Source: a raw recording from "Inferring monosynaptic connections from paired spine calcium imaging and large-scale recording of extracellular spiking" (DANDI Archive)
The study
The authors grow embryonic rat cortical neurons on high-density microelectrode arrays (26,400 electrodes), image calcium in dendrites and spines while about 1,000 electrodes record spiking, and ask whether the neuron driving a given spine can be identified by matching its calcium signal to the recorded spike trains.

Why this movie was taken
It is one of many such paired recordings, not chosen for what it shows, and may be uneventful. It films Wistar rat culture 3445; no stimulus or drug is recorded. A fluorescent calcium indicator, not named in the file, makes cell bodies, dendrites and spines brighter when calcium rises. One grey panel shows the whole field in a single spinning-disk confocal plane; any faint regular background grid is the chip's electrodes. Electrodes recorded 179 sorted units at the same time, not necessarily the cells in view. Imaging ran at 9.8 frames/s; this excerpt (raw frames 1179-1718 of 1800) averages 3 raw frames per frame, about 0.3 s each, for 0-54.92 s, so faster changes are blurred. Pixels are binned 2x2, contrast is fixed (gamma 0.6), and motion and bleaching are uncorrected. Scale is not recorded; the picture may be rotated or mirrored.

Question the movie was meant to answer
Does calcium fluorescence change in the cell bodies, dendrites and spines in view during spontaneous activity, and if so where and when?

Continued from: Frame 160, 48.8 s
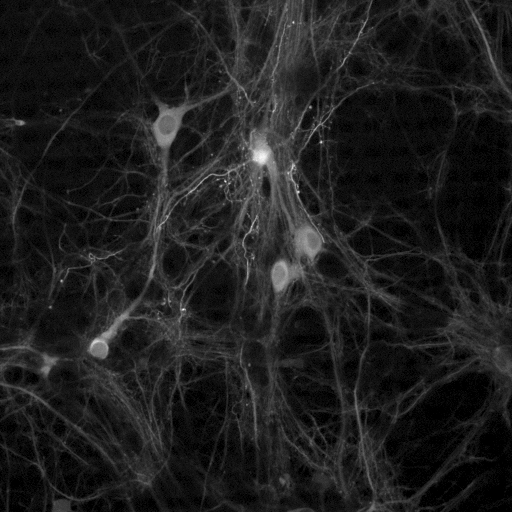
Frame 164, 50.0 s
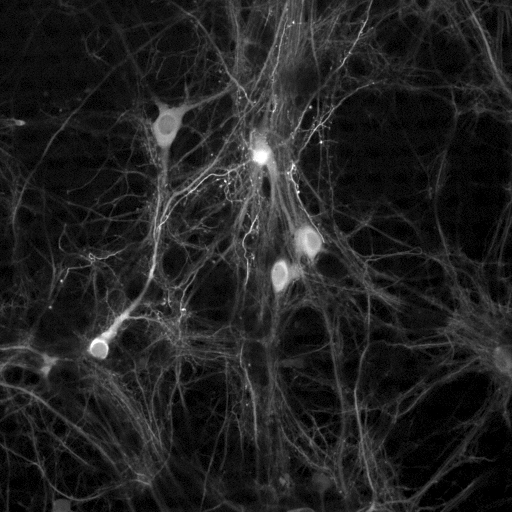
The network fired another shared burst, about three seconds after the last, and three cells carried their activity past its peak. By 49.1 s the paired somata, multipolar neuron and mesh were all bright, and the mesh was already fading at 49.4 s. The lower-left neuron made most of its rise with the others, so it hardly lagged, but its soma then held that level and is still bright at 50.0 s, probably because it kept firing.

The knobbly neurites also peaked with the burst, along shafts and spine-like protrusions, and outlasted the mesh through 49.7 s, together with the edge neuron, while the central soma stayed very bright. Sustained spiking or dendritic depolarisation after the shared volley would explain this, and their matching decay again suggests common drive. Some branches near the ascending dendrite overlap, so not all can be assigned.

The spiny neuron's discharge at 48.2 s came about a second before this burst, and its plateau at 27.3-28.2 s also preceded one. It may be an early recruit; most bursts lacked such a lead, so a triggering role is unproven.

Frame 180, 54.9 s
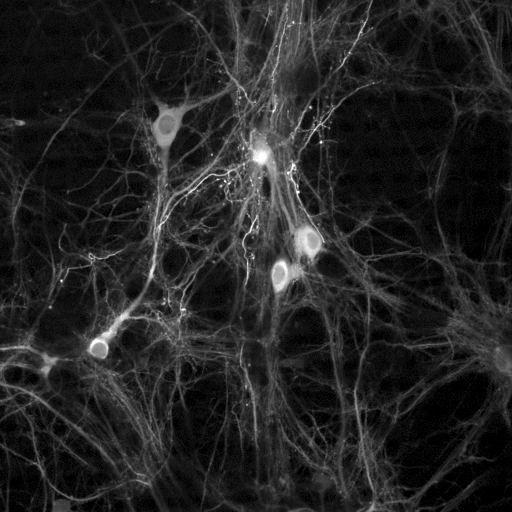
The network fired two more shared bursts, peaking at about 52.3 and 54.5 s, 3.3 and 2.1 seconds after the ones before them. Between bursts the multipolar neuron fired weakly by itself at 50.3-50.6 s and the thin descending neurite stayed active, but calcium had drained almost everywhere by 51.5 s. At 52.2 s the paired somata, knobbly neurites and mesh were rising; by 52.5 s they and the lower-left neuron were strongly raised. Most of that signal was gone by 53.4 s, and the field was quiet at 54.0 s.

The second burst built up over 54.3-54.6 s and recruited the paired somata, knobbly neurites, edge neuron and mesh about as strongly, but the multipolar neuron only half as much, so participation still varies from burst to burst. The lower-left neuron lagged in both: it had hardly begun to rise at 52.2 and 54.3 s, and at 54.9 s its soma and ascending dendrite are still brightening while the mesh fades.

The spiny neuron was dim at 51.5 and 54.0 s, so these bursts lacked a lead from it, weakening any triggering role. As the excerpt ends, spines still brighten with their shafts, so single synaptic inputs cannot be isolated by eye.

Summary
These cortical neurons form a recurrent network that excites itself without any recorded stimulus. Glutamatergic synapses probably recruit most cells together. Spikes then open voltage-gated calcium channels, and pumps, exchangers and buffering lower calcium over the next second or so. The field showed nineteen widespread bursts, 1.8-5.5 s apart, including at 4.6-4.9, 9.8, 19.0, 33.1, 39.9, 49.1 and 54.6 s. Each coincided with a strong peak of firing on the electrodes; weaker peaks, as at 13.1, 31.1 and 37.8 s, accompanied partial or single-cell events. Most bursts built up within one or two 0.3 s frames, and thin neurites cleared before somata.

Cells also fired apart from the bursts: the multipolar neuron at 1.8, 3.4 and 37.4 s, and the lower-left neuron at 8.9, 17.2, 38.0 and 44.2 s. The multipolar neuron joined the early bursts strongly, nearly dropped out around 15-25 s, then returned. The knobbly, spiny neurites brighten and fade as one, and the central soma follows them, so they probably form one neuron. It held calcium high at 0-1.2 and 27.0-29.1 s and discharged at 48.2 s. A thin branching process, probably an axon from a cell outside the field, lit across all its branches at least 27 times between bursts. It often preceded bursts by about a second, little more than chance predicts. No cell consistently preceded the bursts, so what ignites them remains unknown.

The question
The movie answers the question partly. It clearly shows calcium changing in somata and dendrites: the paired somata and mesh rise at 0.3-0.6, 9.8, 39.9 and 52.5 s, and the lower-left soma and ascending dendrite brighten between quiet at 32.5 s and activity at 54.9 s. Spine-like protrusions also brighten, notably at 9.8, 39.9, 48.2 and 54.6 s, but together with their shafts. No spine-like spot brightened apart from its surroundings between bursts. Events much smaller or briefer than a burst response would have been missed, and inputs during bursts are masked. Nor can this excerpt alone link a spine to a presynaptic neuron. That needs per-spine traces, with the shaft signal removed, matched to the electrode spikes.

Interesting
1. The lower-left neuron often peaks after the mesh (15.6, 23.0, 24.9, 29.1 and 54.9 s), but not at 7.1, 20.9 or 42.3 s, and it was active before the bursts at 27.0 and 46.0 s. Inhibition early in bursts could delay it, or its excitatory drive could vary. I am fairly sure of the lag, unsure of its cause. Whole-cell recording with and without GABA-A block would test this, allowing for altered bursts.

2. The knobbly neurites and the lower-left edge neuron stayed bright together at 0-1.2, 27.0-29.1 and 47.9-49.7 s, and remained closely correlated after the shared burst signal was removed. They could share input or be connected, but the edge neuron's nearly separate activity at 12.0 and 38.0 s argues against strict coupling. I am fairly sure of the correlation, unsure of its cause. Paired patching would test it.

3. In the paired somata, nuclear signal lagged the cytoplasm by up to 0.3 s and outlasted it (32.8-34.7, 42.3-43.0 and 46.0-46.6 s). Repeated bursts could thus influence calcium-dependent transcription; in hippocampal neurons calcium enters the nucleus freely (PMC1950097). My confidence is moderate, because out-of-focus cytoplasm may contribute. A nucleus-targeted indicator and CREB phosphorylation staining would test it.

